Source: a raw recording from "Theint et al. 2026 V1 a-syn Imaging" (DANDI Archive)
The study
The authors inject primary visual cortex (V1) of Thy1-jRGECO1a mice with alpha-synuclein pre-formed fibrils, which seed aggregates in neurons, or with a control solution, and image the awake mice through a cranial window over the following months, as a model of early Lewy body dementia.

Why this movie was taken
It is one of many recordings made to compare spontaneous and visually evoked activity across mice and months. Mouse 967, awake and head-fixed, 6 months after injection; whether it received fibrils or control is not stated. Two-photon imaging of upper-layer V1. Left: jRGECO1a fluorescence (calcium indicator, brighter when neurons and their processes fire; it does not report aggregates). Right: same field, dF/F against each pixel's 30th percentile in this clip, 0% black to +61% white; faint flickering grain is photon noise. Protocol: 1 s gratings in one of 8 directions, shown to the opposite eye, with 3 s gray between; onset times and directions are not in the file. Excerpt of raw frames 607-1206 of 1500 (10 Hz), 4 averaged per frame (0.4 s), 0-59.6 s, rigidly aligned; depth motion and bleaching uncorrected. Pixels 1.1 µm. Not chosen for its content; may be uneventful.

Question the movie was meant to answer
Which neurons or processes, if any, change in fluorescence while gratings are presented, when, and where in the field?

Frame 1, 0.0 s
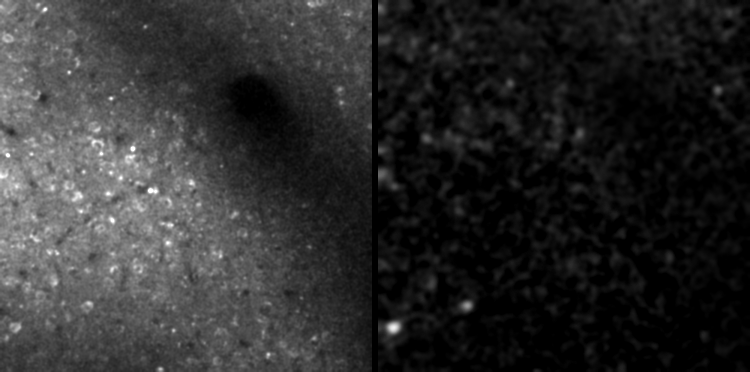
The system is a patch of upper-layer V1 in an awake mouse, where excitatory neurons, mostly pyramidal cells in Thy1 lines, carry jRGECO1a. Their somata appear as rings because the indicator largely stays out of the nucleus, and the haze between them is neuropil, the dendrites and axons of many cells. The broad dark band is probably the shadow of a surface vessel that absorbs and scatters light, so weak signal there cannot be read as silence. Some very bright, compact spots may be processes cut in cross-section, filled cells, autofluorescent deposits or indicator trapped in lysosomes, which these mouse lines accumulate (PMC6181368).

When a neuron fires, calcium enters through voltage-gated channels and jRGECO1a brightens within tens of milliseconds. In V1 of Thy1-jRGECO1a mice it then loses half its signal in about 110-180 ms (PMC6181368), so a brief burst should be largely gone one or two of these 0.4 s frames later. In mouse V1, gratings typically drive sparse, direction-tuned subsets of cells, while running and arousal change activity across the population. The recording probes whether that activity is altered months after fibril seeding, although this animal's treatment is unknown.

At this moment, most of the population is near its baseline. Two ring-shaped somata well away from the vessel stand out in dF/F, so these two cells have probably just fired. A weaker rise lies at the field's edge, and the neuropil gives only faint, patchy signal. Without onset times, these transients could be spontaneous or evoked.

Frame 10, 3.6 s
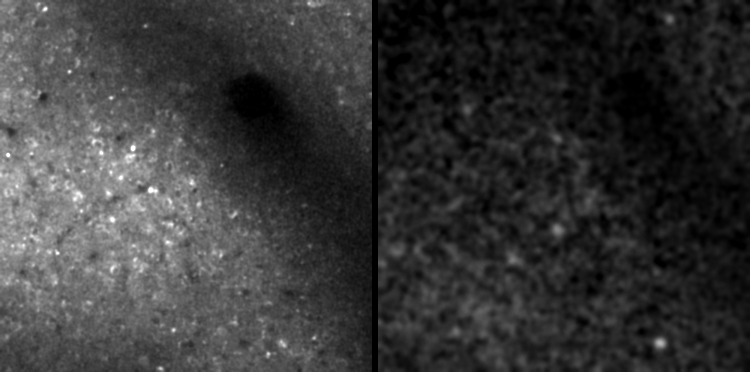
Activity passes among a few scattered neurons rather than recruiting the local population together. A near-side cell not evident at 0.0 s fires strongly at 0.4 s, rising about 90% above baseline, has halved by 0.8 s and is gone by 1.2 s, while the two somata active at the start fade over the same period. Another soma brightens at 1.2 s and stays bright at 1.6 s, then is back at baseline by 2.4 s. The largest event belongs to a cell beyond the vessel shadow, which starts at 2.4 s, about doubles its fluorescence at 2.8 s and is fading at 3.2 s. By 3.6 s a new compact signal has appeared far from the earlier ones. Falls this quick fit short spike bursts followed by calcium clearance, and a cell bright for two frames has probably kept firing.

The neuropil also rises diffusely around 1.2-1.6 s, drops by 2.0 s and rises again at 3.6 s. Shared synaptic input or arousal could cause this. Static bright spots keep their contrast through the 3.6 s rise, so a large depth shift is unlikely, though a small one cannot be excluded. Sparse firing would suit either tuned responses or spontaneous activity.

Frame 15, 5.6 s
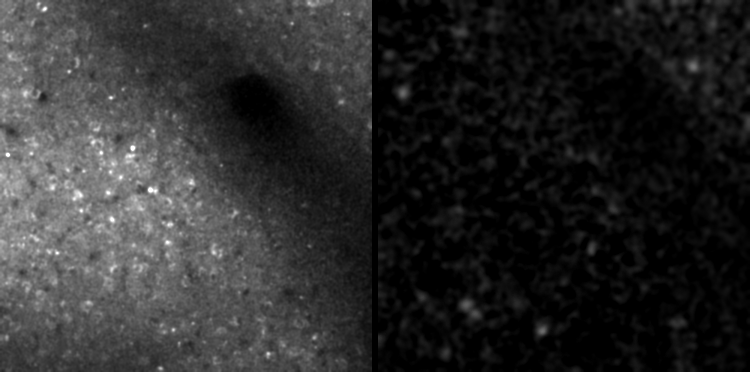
Three separated neurons fire almost together about 5.2 s, the clearest co-activation so far. Their somata become strongly bright in dF/F while most neighbours stay near baseline. One shows a faint rise at 4.8 s, so its calcium entry probably began slightly earlier, and it is back near baseline by 5.6 s. The other two are dimmer but still visible then, as expected while calcium is being cleared. A weak pair beside the first cell and a cell beyond the vessel are also raised at 5.6 s.

These cells may share a preferred direction or a common input. The first of the three is also the soma that fired at 1.2-1.6 s, so the same neuron has now burst twice about 4 s apart. That matches the stimulus cycle, but a single interval cannot establish locking.

The diffuse neuropil rise at 3.6 s vanishes by 4.0 s, then the background keeps flickering. A drop within one frame is compatible with fast indicator decay, so brief shared synaptic input remains a fair explanation.

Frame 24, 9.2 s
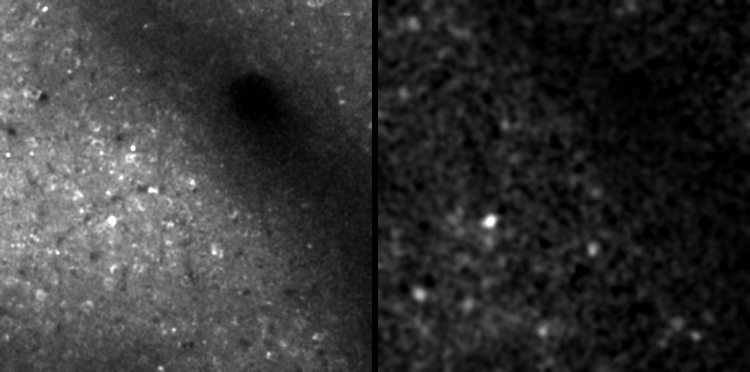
Scattered neurons become active together at 9.2 s, after about 2 s in which only a few cells rise modestly, mostly near 7.6 s. One compact cell brightens most, with two clear companions, one toward the vessel and one far from it, plus several weaker somata. None of the three stands out at 8.8 s, so calcium rose within about one frame, as expected for a short spike burst. The strongest was already a bright spot at rest; its large rise argues for a live, calcium-responsive cell or process rather than an inert deposit.

Before this, a neuron beyond the vessel fired alone near 6.4 s, dimmed by 6.8 s and was gone by 7.2 s. It is the cell that fired at 2.8 s.

Membership is only partly new: the companion far from the vessel also took part at 1.2 and 5.2 s, and the one toward the vessel rose weakly at 5.2 s. Bursts near 1.2, 5.2 and 9.2 s give two intervals of about 4 s with a recurring cell, strengthening the case for grating-evoked responses, while the changing partners would suit different directions. The 6.4 s event probably reflects spontaneous firing or a response with different timing. Neuropil also rises at 9.2 s, perhaps from shared input.

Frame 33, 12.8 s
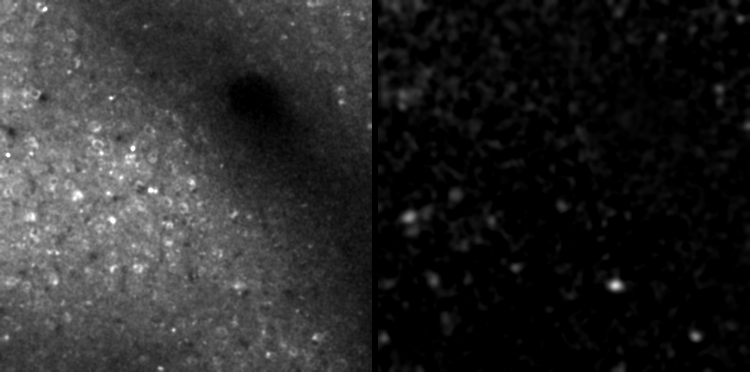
The population enters its broadest and longest activation so far. Many scattered neurons rise at 11.2 s, including a loose group far from the vessel and a close pair beyond it. By 11.6 s four widely spaced somata dominate, and two of them, one beside the vessel shadow and one in the loose group, stay strong at 12.0 s. With an indicator this fast, that means continued spiking rather than slow clearance. Most have faded by 12.8 s, when a different cell is brightest.

That cell is the near-side neuron that fired at 0.4 s. It rises at 12.4 s and peaks at 12.8 s, about three stimulus cycles after its first burst, as a tuned neuron would if it skipped the gratings between.

Neuropil stays raised from 11.2 to 12.0 s, so shared input or arousal is plausible. The wide burst starts about 2 s off the earlier 4 s rhythm, so it may be spontaneous, state-related or a response with different timing. After the 9.2 s burst, the cells and background had dropped together by 9.6 s, and one cell fired again at 10.4 s.

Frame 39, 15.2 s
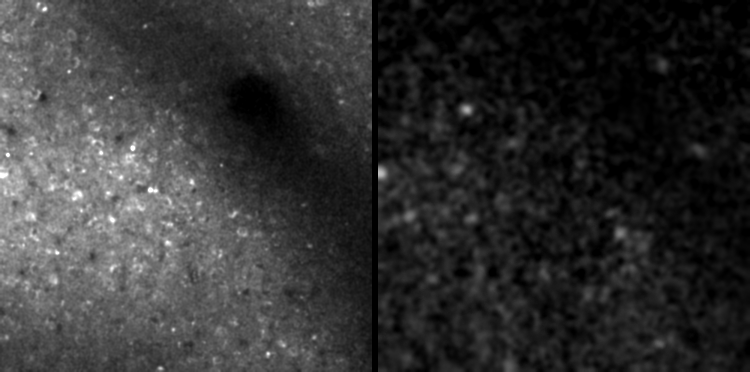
Activity narrows to almost a single neuron, then passes to a small, dispersed group. At 13.2 s a cell beyond the vessel fires strongly, doubling its fluorescence while the population around it is quiet. It is the cell that fired at 2.8 and 6.4 s. Its signal fades through 13.6 and 14.0 s, slowly enough that a few more spikes probably follow the burst. Two of the neurons that dominated the 11.6-12.0 s activation then fire again: one far from the vessel brightens at 14.0 s and stays raised through 14.8 s, suggesting repeated spiking, and the one beside the vessel shadow builds gradually over the same period. Two or three others join at 14.8 s.

The 13.2 s event falls 4 s after the 9.2 s burst, but one cell adds little evidence for grating locking, and the later group starts at about 14.0 s.

At 15.2 s neuropil rises broadly as the 14.8 s cells dim and a few others brighten. Static bright spots keep their contrast, so neuropil calcium is a better explanation than a depth shift. At 13.6 s the background falls to its lowest level so far, about 9% below resting brightness, probably a moment of very low neuropil activity.

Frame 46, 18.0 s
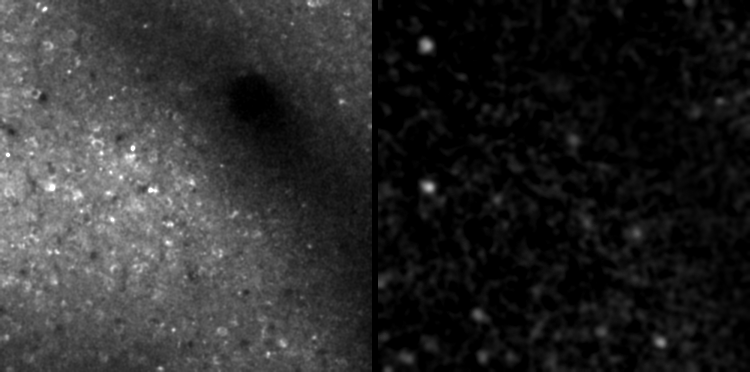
The population goes from near-silence to a rolling activation in which different scattered neurons take turns. The broad neuropil rise at 15.2 s is gone by 15.6 s, as fast indicator decay allows once shared input stops. One weak soma remains raised through that drop, so it has probably fired.

Activity restarts by 16.4 s. Several neurons are active by 16.8 s, including a group far from the vessel and a cell beyond it, but most have faded by 17.2 s as others appear. One cell on the near side stays raised from 16.8 to 17.6 s, consistent with repeated spiking. Two others brighten at 17.6 s and remain bright at 18.0 s; their persistence while the background falls argues for local somatic calcium.

Neuropil is high from 16.4 s and peaks around 17.2 s, perhaps from shared input or arousal. That fits the 4 s series again, but the activity starts earlier and spreads over more than a second, so this interval alone does not prove grating locking.

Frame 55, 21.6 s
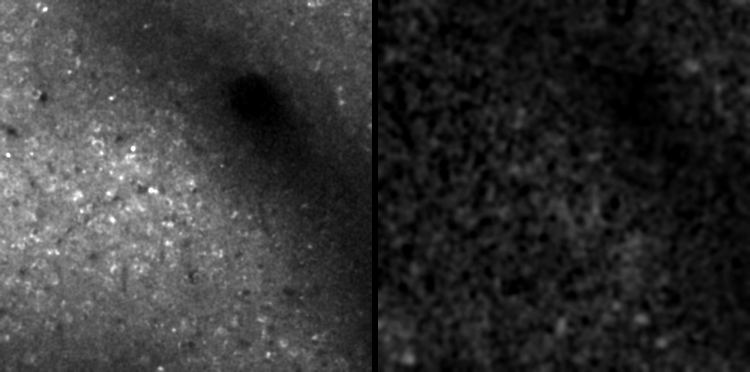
Firing passes between small groups of neurons, without one population-wide burst. By 19.2 s two neighbouring somata far from the vessel, already rising at 18.8 s, brighten strongly, and both are at baseline by 20.0 s, when a small cluster elsewhere on the near side and a close pair beyond the vessel are active. One cluster cell fades gradually through 20.8 s, and the pair dims alongside it. As this outlasts indicator decay, these cells probably keep firing at a low rate. Three other near-side cells appear at 20.4 s but are largely gone by 20.8 s. Neighbours firing together probably share input, though none of this is tied to a known grating.

At 21.2 s another scattered set fires, led by a cell near the field's edge that was also active at 11.6-12.0 and 18.8 s. By 21.6 s no neuron stands out strongly, yet neuropil is diffusely raised. Static bright spots keep their contrast, so calcium in dendrites and axons, perhaps from input that drives few of these somata, explains the rise better than a depth shift.

The two bright cells at 18.0 s are nearly gone by 18.4 s, as expected when their spiking stops. Activity is spread over much of the 4 s cycle, so this interval does not settle grating locking.

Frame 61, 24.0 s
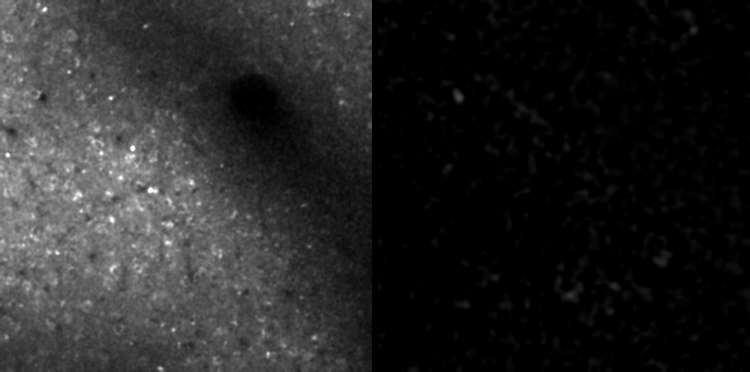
The population moves from isolated firing to a brief group activation, then falls nearly silent. At 22.0 s one near-side soma, also active at 20.4 s, brightens against a quiet background and is weak by 22.4 s. The cell beyond the vessel that fired at 2.8, 6.4 and 13.2 s, already faintly raised at 22.0 s, then peaks at 22.4 s, more than doubling its fluorescence, and fades through 22.8 s, as expected for a short spike burst.

Several near-side neurons join at 22.8 s and more at 23.2 s, with neuropil raised. One of them stays bright through 23.6 s after the background has dropped, so somatic calcium, probably from repeated spiking, explains it better than a field-wide change. It is lost by 24.0 s, which a fast indicator allows as soon as spiking stops.

The 21.6 s neuropil rise ends by 22.0 s, probably as shared input subsides. Wide activity at 11.2, 19.2 and 23.2 s is spaced by multiples of 4 s, as the earlier bursts were, but about 2 s apart from them in the cycle. Two response timings within each grating cycle could produce both series.

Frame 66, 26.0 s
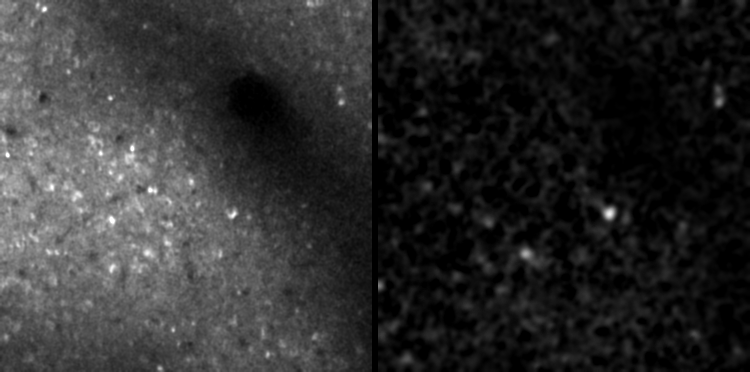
V1 emerges from about a second of near-silence into sparse, sequential firing. A cell beyond the vessel, faint at 24.4 and 24.8 s, brightens clearly by 25.2 s, as does a near-side neuron far from it. Both stand out against a dark background, so local calcium entry is the best explanation. The near-side cell is still raised at 25.6 s but nearly lost by 26.0 s, consistent with a short burst followed by clearance.

The strongest response comes at 25.6 s from a soma beside the vessel shadow that was not evident at 25.2 s. It far exceeds the diffuse rise around it and stays just as bright at 26.0 s, which with this indicator means continued firing. It is the soma that dominated at 12.0 s. A close pair far from the vessel is raised only at 25.6 s.

The field-wide rise at 25.6 s leaves static structure sharp, so neuropil calcium probably contributes most. The whole image softens at 26.0 s, a brief movement that makes the cell newly bright then less certain. This activity fits the first 4 s series, but gradual recruitment still leaves grating locking unproven here.

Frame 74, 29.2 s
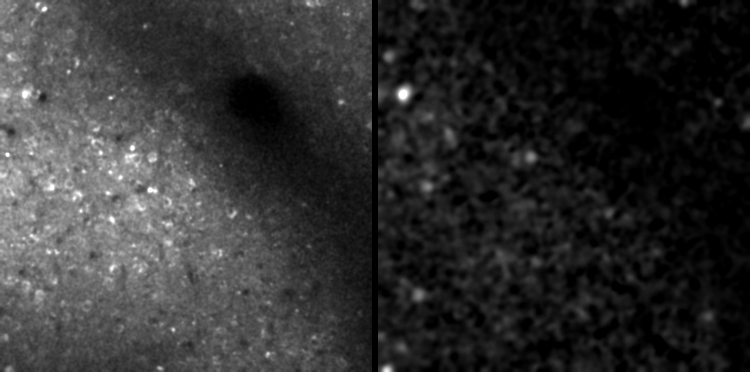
Activity passes through several scattered neurons, falls almost silent, then restarts in a few cells. The strong soma beside the vessel shadow is nearly back to baseline by 26.4 s, when several other near-side neurons brighten. One of these, weak at first, is stronger by 26.8-27.2 s and gone by 27.6 s, suggesting further spikes before clearance. A cell beyond the vessel is the strongest, peaking at 26.8 s and fading through 27.2 s, and a small group at the near-side edge stays raised through 27.6 s, probably from repeated firing, but little remains at 28.0 s.

At 28.4 s neuropil brightens across the field, by about 11%, with a strong cell at the near-side edge and a few weaker ones. By 28.8 s a different near-side cell, one that fired at 1.2 and 5.2 s, fires strongly. It fades by 29.2 s, when a soma far from the vessel, also active at 5.2 s, shows the largest rise. Neither stood out in the frame before its peak, so local spike bursts fit best, while the neuropil rise probably reflects shared input.

The 29.2 s peak fits the first 4 s series, but scattered firing between peaks leaves locking open in this interval. The cell newly bright at 26.0 s is still raised at 26.4 s, making real calcium entry likely despite the movement then.

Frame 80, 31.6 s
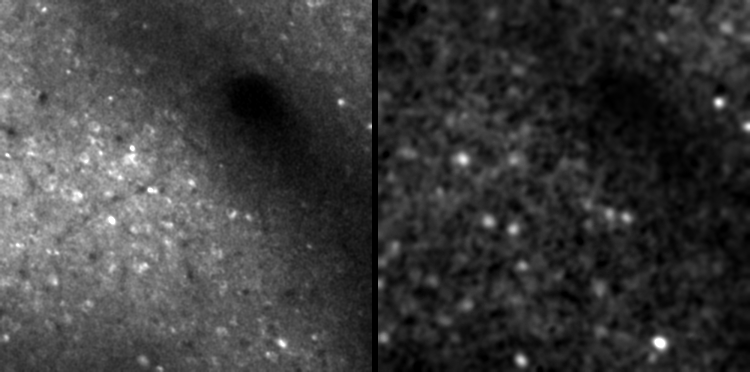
The population enters its broadest activation so far, within which two neighbouring near-side neurons show clear sustained activity. One is faint at 30.0 s. Both rise by 30.4 s, peak at 30.8 s and remain raised at 31.6 s. Gradual build-up over several frames points to repeated spiking and calcium accumulation, perhaps driven by shared input. Their signals persist while the background changes, so a field-wide artefact cannot easily explain them. From 30.0 s onward more scattered cells are active in every frame than in the 11.2-12.0 s burst, most of them on the near side.

A different pattern precedes this: at 29.6 s a single soma fires strongly against a quiet background, with short extensions that are probably calcium-filled proximal dendrites, and is nearly gone by 30.0 s as other scattered cells appear. Another near-side cell climbs from 30.4 s and is strongest by 31.2-31.6 s, when two cells beyond the vessel are also raised.

At 31.6 s somata and static spots soften slightly, so brief movement makes the cells newly bright in that frame less certain. The activation lasts beyond 1 s, so a single grating is unlikely to explain all of it; a change in arousal could add to it.

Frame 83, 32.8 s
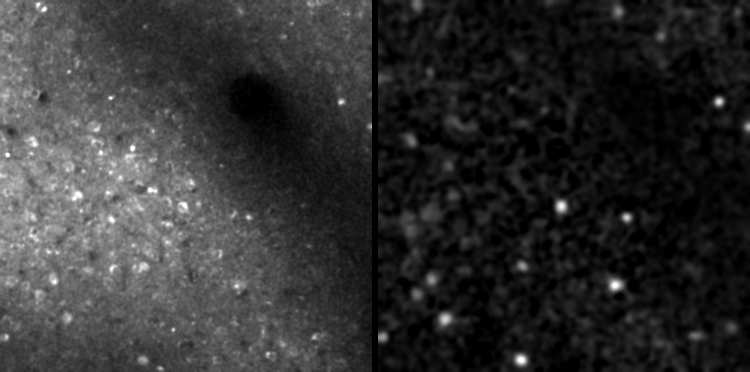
Activity passes from the neighbouring near-side pair to a new, scattered set of neurons, while the population stays widely active. The pair dims at 32.0 s, is barely visible at 32.4 s and is gone by 32.8 s, as expected when spiking stops and calcium is cleared.

A soma near the vessel shadow rises sharply at 32.0 s, with a short extension that is probably a proximal dendrite. It dips at 32.4 s and recovers at 32.8 s. Static structure is sharp at 32.4 s and the indicator decays well within one frame, so a second burst is the best reading. A cell beside the vessel shadow follows the same course. Another near-side cell, strong at 32.0 s, fades, while one far from it appears at 32.4 s and another builds through 32.8 s. The one appearing at 32.4 s is the neuron that fired at 0.4 and 12.4-12.8 s. Its strong bursts are spaced by whole multiples of 4 s, good evidence that this cell at least follows the gratings.

The two cells beyond the vessel stay raised throughout, making their firing at 31.6 s more credible. The brightest cell at 31.6 s vanishes in one frame, as clearance permits. Staggered onsets elsewhere would suit cells with different preferred directions, or spontaneous firing.

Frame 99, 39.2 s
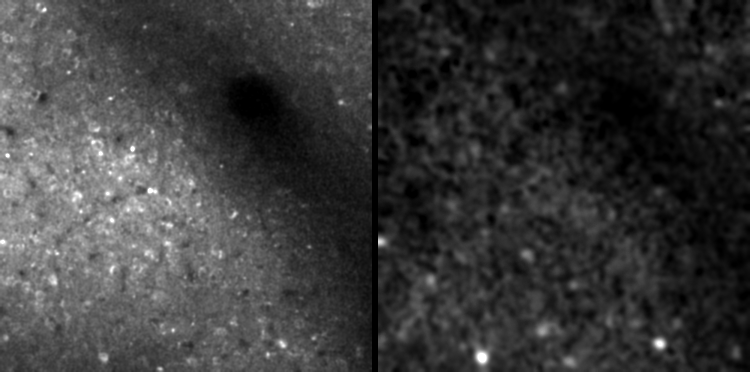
The scattered activation continues with partly changed membership, then collapses into near-silence. The cell beside the vessel shadow is now the strongest sustained responder, holding about a 70% rise from 33.2 to 34.0 s and fading through 34.4 and 34.8 s, so it has probably fired repeatedly for about 2 s. One of the 30.8 s pair fires again at 33.6-34.0 s without its partner. The two cells beyond the vessel remain raised, about 2.4 s after 31.6 s, so repeated firing is likely there too. By 34.8 s most of this group has faded, as expected for clearance.

One modest near-side cell is raised on and off from 34.4 to 37.2 s and is faint at 38.0 s, suggesting low-rate firing. At 37.2 s two neurons toward the far edge brighten and a cell active at 32.8 s fires again; all are quiet at 38.0 s. One of the two, with a near-side partner, also fired at 5.2 s, so part of that ensemble has recurred 32 s later, eight stimulus cycles. A cell faint at 38.0 s is strong by 39.2 s, joined by a brighter one.

Neuropil rises again at 39.2 s with static structure still sharp, so shared input is a better explanation than a depth shift. The 37.2 s recurrence supports grating-driven firing, though eight cycles could match by chance.

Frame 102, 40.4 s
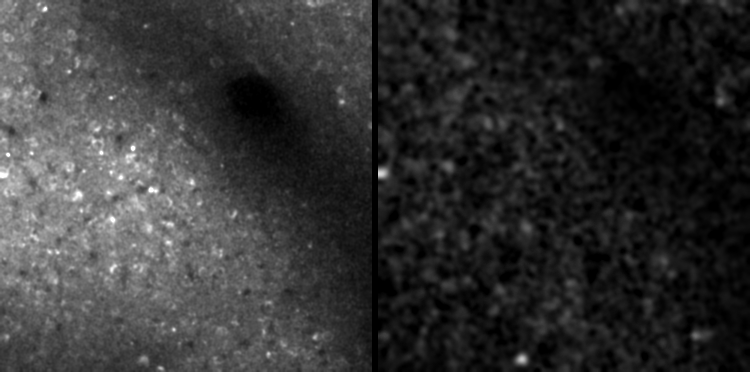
The population falls almost silent again, then restarts in two different neurons. Of the pair active at 39.2 s near the field's far edge, the weaker stays bright at 39.6 s while the neuropil darkens, so continued spiking is the best explanation. The brighter one is lost within that single frame, as a short burst should be when jRGECO1a clears within a frame. Another near-side soma rises only at 39.6 s.

At 40.0 s no neuron stands out strongly and neuropil is low across the field. By 40.4 s two widely separated near-side somata brighten sharply, far beyond the modest neuropil recovery, so short local spike bursts are likely. The one near the field's far edge is the cell that fired at 32.8-33.2 and 37.2 s. A weaker cell, faintly raised at 40.0 s, is slightly stronger too.

Two or three cells restarting could be sparse spontaneous firing, but the return of a recently active neuron about 3-4 s after its last burst also suits a grating response.

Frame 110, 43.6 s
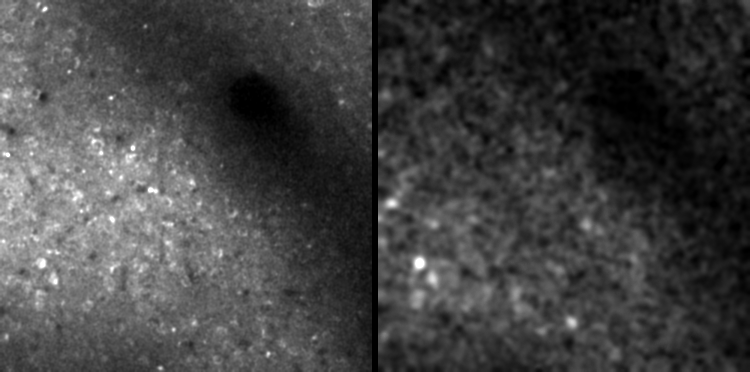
V1 stays sparse for about 3 s, broken by one small burst, then a local group of near-side neurons fires abruptly. Both strong somata from 40.4 s fall by 40.8 s, as clearance predicts. At 41.2 s several near-side cells fire with near-side neuropil while the tissue beyond the vessel stays dark. They include one of the 40.4 s somata, which is bright again before fading at 41.6 s, and a cell far from the vessel that last fired at 37.2 s, 4 s earlier. A cell beyond the vessel brightens at 41.6 s and is weaker at 42.0 s, and a different near-side cell rises modestly at 42.4 s.

Neuropil begins rising at 42.8 s and reaches the largest field-wide increase so far, about 14%, at 43.6 s. One soma is then very bright, with two weaker neighbours and two separated cells, none prominent just before. Static bright spots keep their contrast and capillaries stay comparatively dark, so the rise comes mainly from the neuropil itself. Shared input could recruit both it and this cluster.

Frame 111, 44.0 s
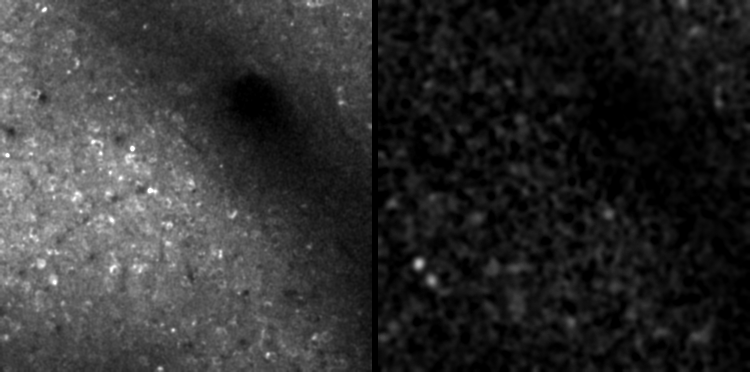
Calcium remains high in two neighbouring near-side neurons while the rest of the 43.6 s activation collapses. The brightest soma and its closest neighbour have both dimmed by 44.0 s but still stand out clearly against a much darker background. Because the indicator loses half its signal in under 0.2 s, their partial fading means a few further spikes after the main burst, and a field-wide artefact would not spare just these two cells. Firing together and fading together, they may share input.

The two separated cells leave only faint signal, as brief firing would. The cluster's third, weaker cell disappears with the neuropil, so it may have been a short burst or bright neuropil.

Neuropil falls across the field within one frame, which fast clearance allows once the shared input ends. Static bright spots change little through the rise and the fall, so a large depth shift is unlikely. A soma near the vessel shadow is weakly raised, but no new strong response begins.

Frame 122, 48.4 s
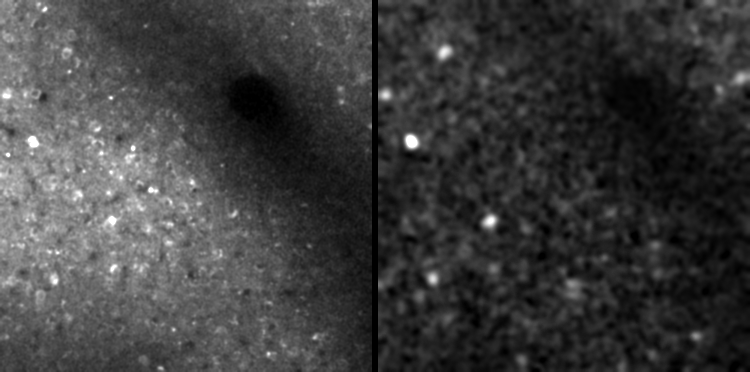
V1 falls almost silent for about 3 s, then several separated neurons become active together. The neighbouring pair is gone by 44.8 s. From 44.4 to 44.8 s the near-side soma that fired at 0.4, 12.4-12.8 and 32.4-32.8 s fires again, and it is back at baseline by 45.6 s. All four bursts begin within the same half-second of a 4 s cycle, strong evidence that this cell follows the gratings. A cell at the near-side edge fades more slowly. By 46.8 s one neuron beyond the vessel fires strongly in an otherwise dark field. It stays nearly as bright at 47.2 s, probably from continued spiking, is dimmer at 47.6 s and nearly gone by 48.4 s, with little sign of field-wide interference.

Neuropil and a very bright near-side soma rise at 48.0 s. By 48.4 s that soma is still intense, with three or four weaker companions and a cell beyond the vessel. One companion appears to be the dimmer member of the 44.0 s pair, now firing again without its partner, so any input they share does not always recruit both. Static structure stays sharp as neuropil rises, so shared input is a better explanation than depth motion.

